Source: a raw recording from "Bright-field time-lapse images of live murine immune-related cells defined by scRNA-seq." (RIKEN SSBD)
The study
Single live mouse cells were filmed in bright field (Nikon Ti2-E, 20x objective), then isolated by an automated cell picker and profiled by single-cell RNA sequencing, which gave each cell its type. One set covers three cell lines (T cell, leukemia, hematopoietic progenitor), the other primary blood mononuclear cells.

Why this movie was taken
It is one of many single-cell recordings that pair label-free images with a sequencing-defined type; it was not chosen for any event. It shows one cell assigned to the T cell line, apparently imaged in a mixture of the three lines (inferred from the file name). No treatment, stimulus or control is recorded; medium, temperature and substrate are unknown. There is no reporter: grey levels are optical contrast and depend on focus. One focal plane, 30 frames, 1 min apart, 0 to 29 min. The field is a 32 x 32 µm crop, apparently re-centred on the cell in each frame, so travel across the dish cannot be read. Frames were enlarged 4x from 100 x 100 pixels (0.08 µm per pixel as shown; original sampling 0.32 µm), with fixed contrast and no averaging.

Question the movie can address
What do the cell's outline, size and internal texture look like over 29 min, and do they change or stay the same?

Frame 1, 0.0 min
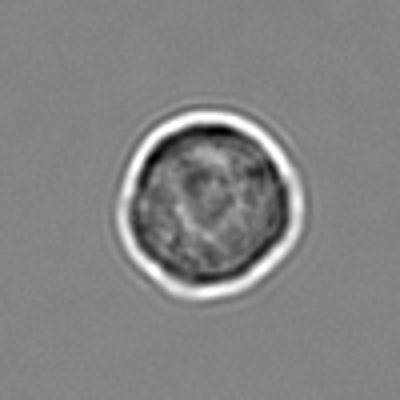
This is a single cell from a mouse T cell line, a lymphoid cell that normally grows in suspension. A large nucleus usually fills most of such a cell, surrounded by a thin layer of cytoplasm with mitochondria and vesicles. Beneath the membrane, a contractile actin-myosin cortex sets the shape: even tension rounds the cell, while local weakening or actin assembly lets it bleb, ruffle or polarise to crawl. The recording asks how far outline, size and interior change over 29 min without a known stimulus, in a cell whose identity comes from later sequencing.

At the start the cell is rounded and unpolarised, about 12-14 µm across, a plausible size for a cycling line and larger than a typical resting T cell. Its margin is continuous and strongly refractile, suggesting an intact membrane, with no leading edge, uropod or detached blebs. The outline is slightly angular, with flattened flanks meeting at blunt corners, so cortical tension is probably not quite uniform. Inside, a mottled texture surrounds a darker central patch bordered by paler bands; this could be part of the nucleus, perhaps a nucleolus or a fold in its envelope, but without a label and in one focal plane I cannot assign it. Nothing indicates division or death.

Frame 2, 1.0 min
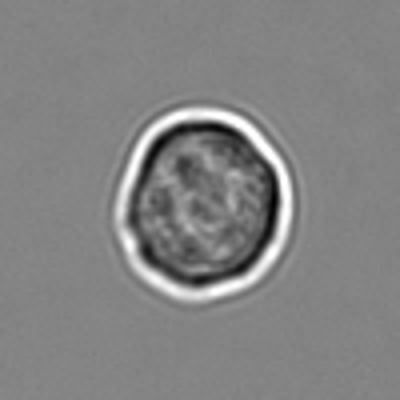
The cell is reshaping gently within a minute, without polarising. It has narrowed across one axis by about 0.7 µm and lengthened along the other by about 0.4 µm. One flank has straightened between two blunt corners, and a shallow notch has appeared on the roughly opposite side. The margin stays continuous, with no bleb, ruffle or leading edge. Small, smooth shifts like these are what an actin-myosin cortex would produce as local tension rises and relaxes, so the corners are probably transient features rather than fixed ones. A slight roll of a loosely attached cell could also present a different profile.

The interior has rearranged only in part: the darker central zone now looks like several smaller dark areas separated by paler bands, one of them within about 1 µm of the original patch, and the overall pattern keeps its orientation. Organelle movement or a small focus change could break up the zone in this way, so it is too early to say whether it is a stable landmark. Projected area is unchanged to within 1%, with no sign of swelling or shrinkage.

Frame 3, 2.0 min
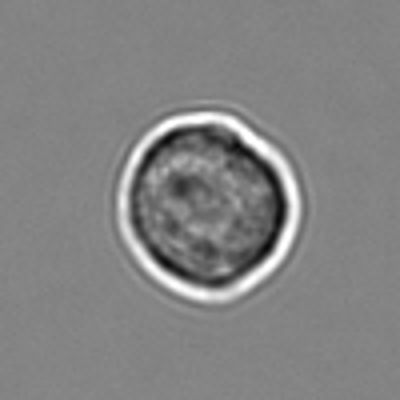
The cell's cortex is still remodelling locally while the body stays rounded. The flank that straightened a minute ago has now folded into a shallow dent. Just beside it, the margin bulges slightly, with a thin grey zone between the outer edge and a dark line inside. That could be an early bleb, with membrane lifting off the cortex, or a small ruffle or fold seen edge-on; one frame cannot separate these. The notch on the opposite side has smoothed out, which supports the idea that these features are transient. The cell has become slightly wider and rounder with little change in length, so there is no clear sign of swelling and still no front or rear.

Inside, three dark patches may be the same ones seen before, each displaced by about 1-2 µm in the same rotational sense. If so, the nucleus or the whole cell has probably turned a little, although focus change and independent organelle movement remain possible.

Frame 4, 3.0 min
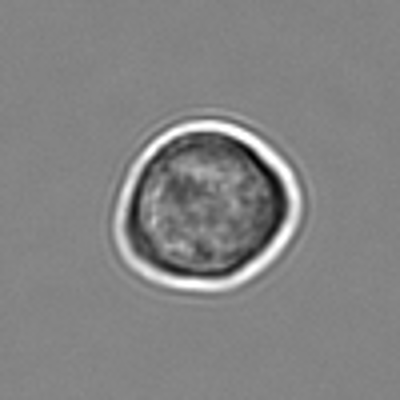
The cell's cortex has smoothed the earlier deformation and pulled the body into a lemon-like shape elsewhere. The dent is now a nearly straight flank and its neighbouring bulge has merged into the rounded margin. The bulge therefore lasted no more than about a minute or two, which suits a small bleb being retracted by reassembled actin-myosin, although a folding ruffle or a roll of the cell could look the same.

Two blunt corners now face each other across the cell. The sharper, on the side roughly opposite the old dent, has a narrow grey zone between the outer edge and the rounder interior. This is probably cytoplasm filling a new, low bulge, perhaps driven by internal pressure where the cortex yields. The cell has shortened by about 1.4 µm across the line joining the corners and lengthened by only about 0.7 µm along it, so its projected area has fallen by about 8%. Its smaller profile could reflect greater height, tilt or a focus shift, so it does not establish volume loss.

Two of the three dark patches stay near their previous positions but look more diffuse, so the suggested rotation has not clearly continued.

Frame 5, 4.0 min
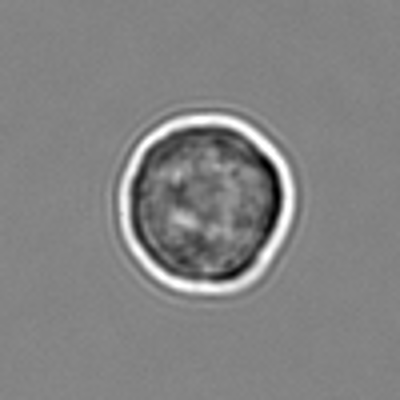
The cell's cortex has pulled in the blunt corners seen a minute ago and returned the body to a nearly circular outline. The grey zone beneath the sharper corner is gone and the margin there is an even curve, so this bulge also came and went within about two minutes. That fits a low bulge pulled back by actin-myosin, though a slight roll could hide a corner too. The cell has narrowed by just under 1 µm along the corners' axis and lengthened by about the same amount across it, so its projected area is almost unchanged: cytoplasm was probably redistributed rather than lost.

The cortex is not uniform yet. One flank is still flattened, and beside it a thin grey crescent lies under the margin, possibly the next low bulge.

Inside, the broad dark patch has given way to a smaller one between two bright spots. Moving organelles, nuclear rotation or focus could explain this.

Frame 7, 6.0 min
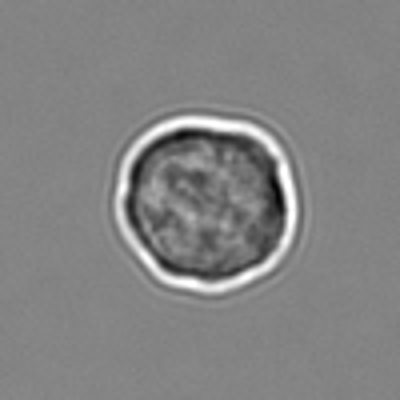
The cell's cortex keeps pushing out and pulling in local bulges, and several regions now deform at once instead of one. At 5 min one side stretched into a blunt corner, and by 6 min this had flattened into a nearly straight flank, so it formed and withdrew within two minutes. Bright granules, probably vesicles or other organelles, lay close behind its margin. Fresh blebs in other cells usually start clear of organelles, so cytoplasm flowing into a yielding region, or a roll of the cell, fits better here than membrane simply lifting off the cortex.

Roughly opposite, a low shoulder over a grey zone has broadened since 5 min and is now set off by shallow dents, which suggests uneven tension around the cortex. The cell narrowed by about 0.5 µm, then widened by about 1 µm as it shortened by about 0.5 µm, consistent with redistributed contents. It still has no lasting front or rear. The granules are no longer distinct, through movement or focus.

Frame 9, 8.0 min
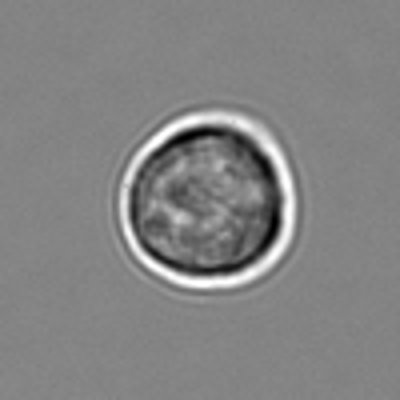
The cell's cortex made and then withdrew its clearest bulge so far, ending almost circular. At 7 min one side bulged out broadly beside a sharp notch, lengthening the cell across that side by just under 1 µm. Under its fainter margin lay a grey crescent and a thin arc that roughly continued the line of the cell body. That layering fits a bleb, with membrane pushed off the cortex by cytoplasmic pressure and the old cortex still beneath it, better than the granule-filled corner at 5 min did; a ruffle or roll remains possible. By 8 min the bulge was gone, so it lasted under two minutes. In other cells a bleb grows for roughly 10-30 s and is drawn back over 1-2 min as a new cortex forms inside it (PMC4632591), so actin-myosin re-forming beneath the membrane probably did this here.

The shoulder and dents seen at 6 min have also smoothed out, suggesting more even tension. The projected area fell by about 6% as the bulge withdrew and the rim became thicker and stronger, which could mean a taller, rounder cell or a focus shift.

Inside, a dark patch bordered by a paler band persists with only about 1 µm of drift, perhaps marking the nucleus.

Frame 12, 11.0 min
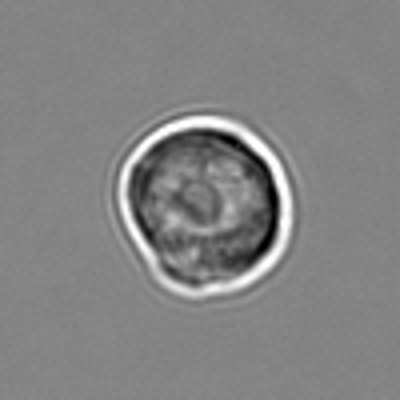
The cell's cortex has lost the even tension it seemed to reach at 8 min and again deforms in several places. Blunt corners with flattened flanks appeared by 9 min and had moved round the margin by 10 min, so the calm lasted only about a minute. By 11 min a low bulge, roughly 4-5 µm wide and under 1 µm high, has formed between two dents where the flank had been nearly straight a minute earlier. Cytoplasm was probably squeezed into a yielding stretch of cortex while its edges stayed taut. Bright granules within it argue against a fresh, organelle-free bleb, though a ruffle or roll remains possible. Overall size is almost unchanged.

Inside, a rounded body about 3-4 µm across now stands out, with a dark border and partial pale rim. It is too small to be the whole nucleus; a nucleolus, nuclear fold or vacuole are guesses, and focus may have revealed it. The dark patch seen at 8 min faded at 9 min, was distinct again about 1 µm away at 10 min, and now lies where the body's dark border is strongest. Patch and body may therefore be parts of one structure seen at different focus.

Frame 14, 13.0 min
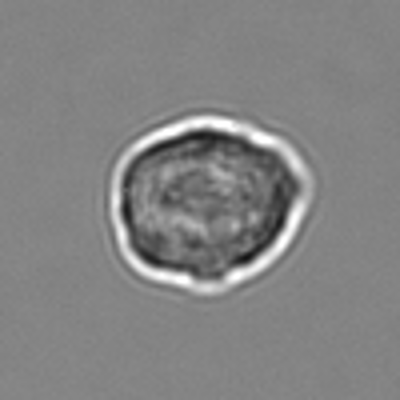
The cell's cortex has shifted from low, broad bulges to sharper, narrower ones, and the cell has made its largest elongation so far. At 12 min the outline was a blunt polygon about as long as it was wide. By 13 min one side has pushed out into a pointed corner, lengthening the cell by almost 2 µm with no matching narrowing across it, and its projected area has grown by about 12% in one minute. The larger profile could mean flattening or tilt rather than swelling, and the weaker dark band inside the rim fits a lower cell, or a focus shift.

The low bulge seen at 11 min became a blunt corner, and near the same place a bump about 2-3 µm wide now sits between two dents. This site has probably stayed weak, with cytoplasm pushed through a narrower gap between taut stretches of cortex. The faint margin over both protrusions fits small blebs or thin ruffles. One minute of elongation does not establish polarity.

The rounded body lost its sharp border by 12 min, but a darker zone bordered by paler bands remains within about 1 µm of its place in both frames, so focus or tilt, rather than loss of the structure, probably explains the blur.

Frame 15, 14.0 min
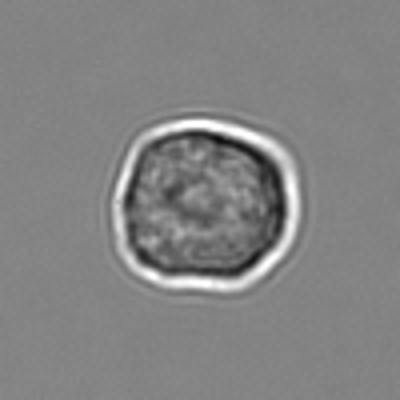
The cell's cortex has pulled in both sharp protrusions but has not restored a round body. The pointed corner is now a broad, smooth curve, and the cell has shortened by about 1.3 µm along that axis without widening across it. Such a quick reversal makes a polarising front unlikely and fits a small bleb or ruffle withdrawn by actin-myosin. The cell stays elongated, though, about 14.6 by 12.8 µm, with its long axis now running between blunt corners. Its projected area has fallen by only about 3%, still some 9% above that at 12 min, so part of the larger profile outlasts the protrusions, as a slightly flatter cell or a focus shift would allow.

The narrow bump at the recurring weak site has become a slightly inward-bowed flank between two of these corners, probably because its cortex re-formed and tightened.

Inside, a small dark patch stays within about 1 µm of its earlier position but now continues into a dark arc around a paler centre. It might be a nuclear fold or border, but remains unidentified.

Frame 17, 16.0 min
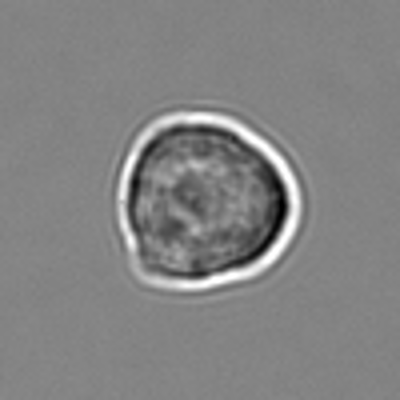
The cell's cortex keeps a three-cornered outline through 15 and 16 min, the same corners and flanks carried over from 14 min while single corners sharpen or relax. Most earlier shapes had gone within a minute or two, so uneven tension is now lasting longer, or the cell is lightly attached to something; the movie cannot tell which.

By 15 min one corner had pushed out over a grey crescent, with a thin pale arc beneath it. As at 7 min, that layering fits a bleb lifted off the old cortex, although a fold or roll remains possible. By 16 min the crescent was gone and the margin there evenly curved, probably because actin-myosin re-formed beneath the membrane. A second corner, at one end of the flattened flank near the recurring weak site, sharpened from a blunt angle at 14 min to a small kink at 15 min and a low bulge at 16 min, with a fainter margin and a shallow dent beside it. The third side has stayed tapered, too briefly to establish polarity.

The profile shrank by about 4% from 15 to 16 min, which a small change in height would explain. Inside, the dark arc has broken up; a central dark patch remains within about 1.5 µm.

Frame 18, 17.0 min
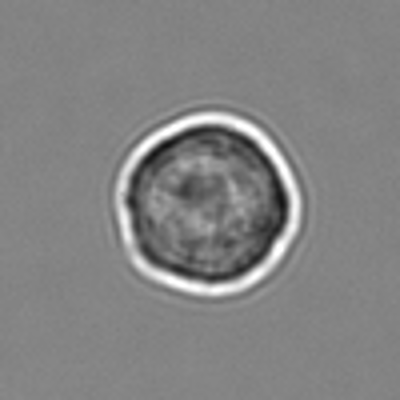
The cell's cortex has released the three-cornered shape within one minute and spread tension more evenly, so the body is rounder again. The low bulge at the recurring weak site is gone: its faint margin has nearly recovered, a continuous dark band lies inside it, and the dent beside it has opened out. That corner had been building since 14 min, so it lasted two to three minutes, longer than the earlier bulges. Actin-myosin re-forming beneath the membrane could have drawn it in, although a roll could also hide it.

The tapered side has filled out too, making it unlikely that the taper was an early front or rear. The cortex is still not uniform: new shallow dents mark two flanks, and low, blunt corners remain. The cell has filled out by about 0.3 µm across its former short axis, with projected area up by only about 1%, so there is no sign of swelling.

Inside, the central dark patch stays within about 0.5 µm but has broadened, while the smaller patch near the old bulge is no longer distinct. Focus or organelle movement could explain both.

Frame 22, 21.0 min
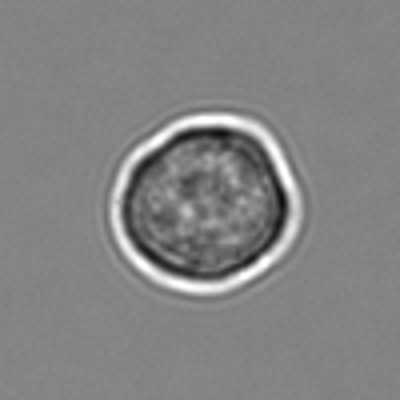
The cell's cortex has given way at a succession of separate sites, and each bulge has been pulled back or flattened within about two minutes. By 18 min a smooth dome about 6 µm wide and 1-1.5 µm high had risen from one side, over a thin arc continuing the body's curve. This is the strongest case yet for a bleb: pressure probably pushed membrane off the cortex, leaving old cortex beneath, while the body narrowed slightly. The dome was gone at 19 min, consistent with actin-myosin re-forming under the membrane.

A faint-margined corner then appeared on a neighbouring flank, followed at 20 min by another roughly opposite it. These sites lie about 90° and 160° apart round the cell, while the central dark patch, about 2 µm off-centre, stayed on the same side and swung by no more than about 50°. In-plane rotation alone is therefore unlikely to have carried one weak site round the cell.

By 21 min the corner seen at 20 min has flattened, though its margin is still a little faint, and shallow dents flank a new shoulder elsewhere, so tension remains uneven. Size is little changed, and no lasting front has formed.

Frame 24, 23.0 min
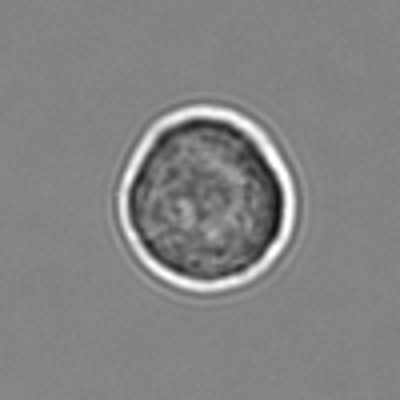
The cell's cortex has evened out its local deformations and drawn the body from a broad, angular shape into a smooth egg. By 22 min the dents beside the shoulder had opened out and a blunt corner on one flank had rounded off, though another flank had flattened and a small notch had appeared. By 23 min these too were smoothed, and two straighter flanks converged on a narrower end. The cell narrowed steadily by about 1 µm in all and lengthened by about 0.5 µm, mainly in the last minute. Cortical contraction around the middle could redistribute cytoplasm this way, although a roll or tilt could show the same profile. The rim is strong all round, with no bleb or ruffle, and one frame of taper does not establish polarity.

Inside, a darker zone about 4-5 µm across, ringed by a paler band, stood out at 22 min but is diffuse now. It resembles the rounded body seen at 11 min, so a real structure may be moving in and out of focus, but it remains unidentified.

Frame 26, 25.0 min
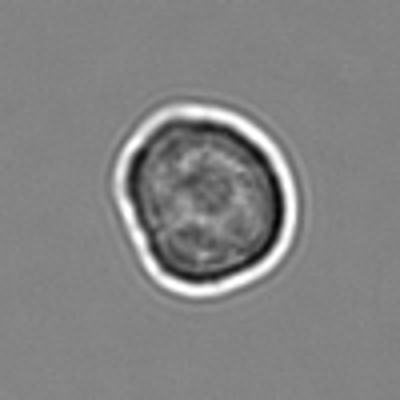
The cell's cortex briefly rounded the egg-shaped body, then flattened it again elsewhere. By 24 min the narrow end had broadened, apart from a small peak about 3 µm wide and under 1 µm high beside shallow dents; the taper was therefore not a lasting front. Bright granules lay close behind the peak, so cytoplasm pushed into a yielding spot, or a small fold, fits better than a fresh organelle-free bleb. The peak was gone by 25 min, probably pulled in by actin-myosin.

By then one flank had flattened into a shallow dent between blunt corners. The cell narrowed by roughly 0.5 µm across that flank and lengthened slightly in other directions, consistent with locally raised tension redistributing cytoplasm, although a roll could do the same.

Inside, a darker zone about 4 µm across, ringed by paler material, reappears faintly at 24 min and more clearly at 25 min. Its recurrence near the centre strengthens the case for a real structure, perhaps nuclear, that focus sometimes hides.

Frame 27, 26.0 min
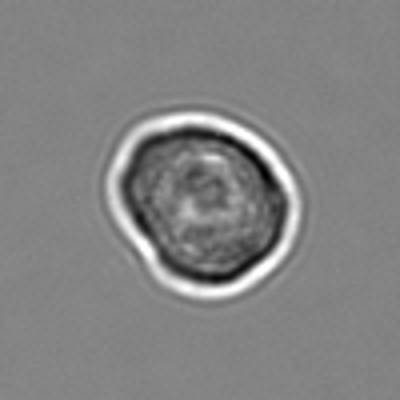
The cell's cortex has tightened across two roughly opposite flanks and pushed the body outward between them. The flank that was dented at 25 min is now drawn in at a single, sharper dent about 1-2 µm further along the margin, and the opposite flank has straightened. The cell narrowed between them by roughly 0.5 µm and widened by up to about 1 µm in another direction with no change in projected area, so cytoplasm was probably squeezed sideways rather than gained or lost.

At one end of the straightened flank, a low corner about 3 µm wide has formed over a grey zone where the dark inner band weakens. It could be a small bleb or a fold. The dent's shift could reflect contraction moving along the cortex or a partial roll.

Inside, the darker zone stays ringed by paler material for a third frame, within about 1 µm, which favours a real structure, still unidentified.

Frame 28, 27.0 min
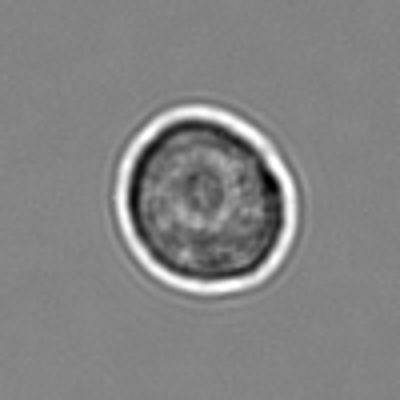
The cell's cortex has relaxed or evened its tension over most of the margin, leaving only low corners. The sharp dent has filled out into a smooth curve, so that contraction was brief too. The cell narrowed by about 1 µm across one direction with almost no lengthening at right angles, yet its projected area fell by only about 1-2%, because the flanks that had been drawn in moved outward again. Cytoplasm squeezed sideways a minute ago has probably flowed back, with no need for a change in height or volume.

At the end of the straightened flank, the low corner has persisted and is now set off by a small notch. A grey zone about 3-4 µm long lies beneath its margin, with a faint inner boundary continuing the body's curve. This layering strengthens the case for a low bleb over old cortex, its neck perhaps held taut, although a fold remains possible. A blunter corner remains further along the margin.

The central darker zone, about 3-4 µm across, keeps its pale ring for a fourth frame within about 1 µm. That supports a real structure, still unidentified.

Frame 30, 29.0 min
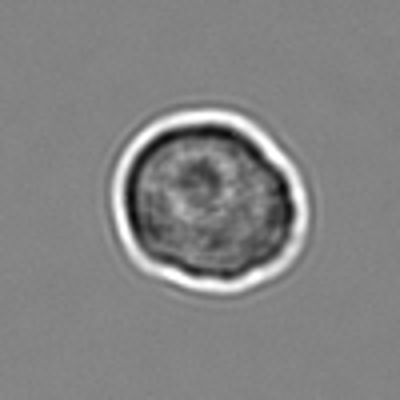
The cell's cortex ends the recording still remodelling, with deformation spreading from one site to several. By 28 min the low corner had merged into an evenly curved shoulder and its grey zone was gone, so it lasted about two minutes. A sharper notch now lay about 2 µm along the margin, beside a grey crescent over a dark arc, suggesting another low bulge over old cortex, or a fold. That layering had gone by 29 min and the notch had opened out.

In the last minute one broad shoulder pushed out by up to about 0.5 µm under a fainter margin. Next to it the margin was drawn in by a similar amount at two dents, leaving a bump about 5-6 µm wide between them. Tightening cortex at the dents probably squeezed cytoplasm into the shoulder where the cortex yielded. From 27 to 29 min the cell widened by about 1.3 µm and shortened by under 0.5 µm, and its projected area rose by about 5% to the largest of the recording. Flattening, tilt or focus could explain this without swelling. The central darker zone persists for a sixth frame within about 1 µm, though its pale ring is now incomplete.

Across 29 min the outline changed every few minutes and projected area varied by about 7% either side of its mean, without lasting polarity, division or visible signs of death.

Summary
A cell in suspension holds its shape through its actin-myosin cortex, which resists internal pressure. Where the cortex weakens, cytoplasm can push outward until the cortex re-forms and contracts. The actin and myosin are not visible here, but this balance probably explains what the cell did. It began rounded with blunt corners (0 min), was nearly circular at 4 and 8 min, and between these made low bulges that disappeared within about two minutes. The bulge at 7 min had a layered margin suggestive of a bleb. Deformation became sharper at 13 min, when one side lengthened by almost 2 µm. That point was gone by 14 min, but the cell then kept a three-cornered outline until 16 min, the clearest shape to persist, and rounded up at 17 min. A dome at 18 min, the clearest bleb candidate, was gone at 19 min. The cell smoothed into an egg at 23 min, narrowed between opposite flanks at 26 min, and ended with a broad shoulder beside two dents at 29 min. It never kept a front or rear, and showed no division or visible sign of death.

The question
The movie answers this partly. The outline is answered clearly: it stays continuous and rounded but changes almost every minute, and on average a shape is no longer recognisable after two minutes, the three-cornered spell at 14-16 min being a clear exception. Two other cells of this line in the same dataset were more elongated and irregular, so this is a comparatively round example, and no cell alone shows what is typical. Size is answered approximately: the projected diameter stays near 12.5-15.5 µm. Projected area dropped by about 8% at 3 min, stayed mostly low until 12 min, rose by about 12% at 13 min and mostly stayed high, ending at its largest; one focal plane cannot separate volume change from flattening, tilt or focus. Internal texture changes in detail but not in plan: a darker central zone about 4 µm across, with a paler surround and a dark patch on one side, recurs in nearly the same place from 0 to 29 min, sharpest at 11 and 25-28 min and faintest at 14-15 min. In four other cells from the dataset, the interior pattern was lost within about ten minutes.

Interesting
1. Bulges at 7, 15, 18 and 27 min lie over a grey zone with a faint inner boundary, and those layers are gone one minute later. In other cells blebs grow in 10-30 s and retract over 1-2 min (PMC4632591), so these could be blebs re-covered by cortex. I am moderately confident for 18 min, less for the others, since folds could look similar. Fast imaging of membrane and F-actin, with and without myosin inhibition, would test this.

2. Bulges at 11, 13 and 16 min arose within about 5 µm of one another. The cortex there may be locally weak, or more weakly attached to the membrane. The interior kept roughly the same orientation, turning by tens of degrees at most, so large rolls are unlikely, but the sites are not exactly the same and confidence is low. Tracking surface-bound beads alongside labelled ezrin and myosin would test it.

3. The central darker zone could be a nucleolus, a nuclear fold or part of the nuclear border moving through focus. From 1 to 2 min the inner pattern turned by about 30° while the outline did not turn with it, which favours a real structure able to move inside the cell. A rounded cell also acts as a lens, which may add to the dark centre and pale ring. I am fairly confident the structure is real, but not of its identity. Z-stacks with DNA, nucleolar and nuclear-envelope labels would identify it.

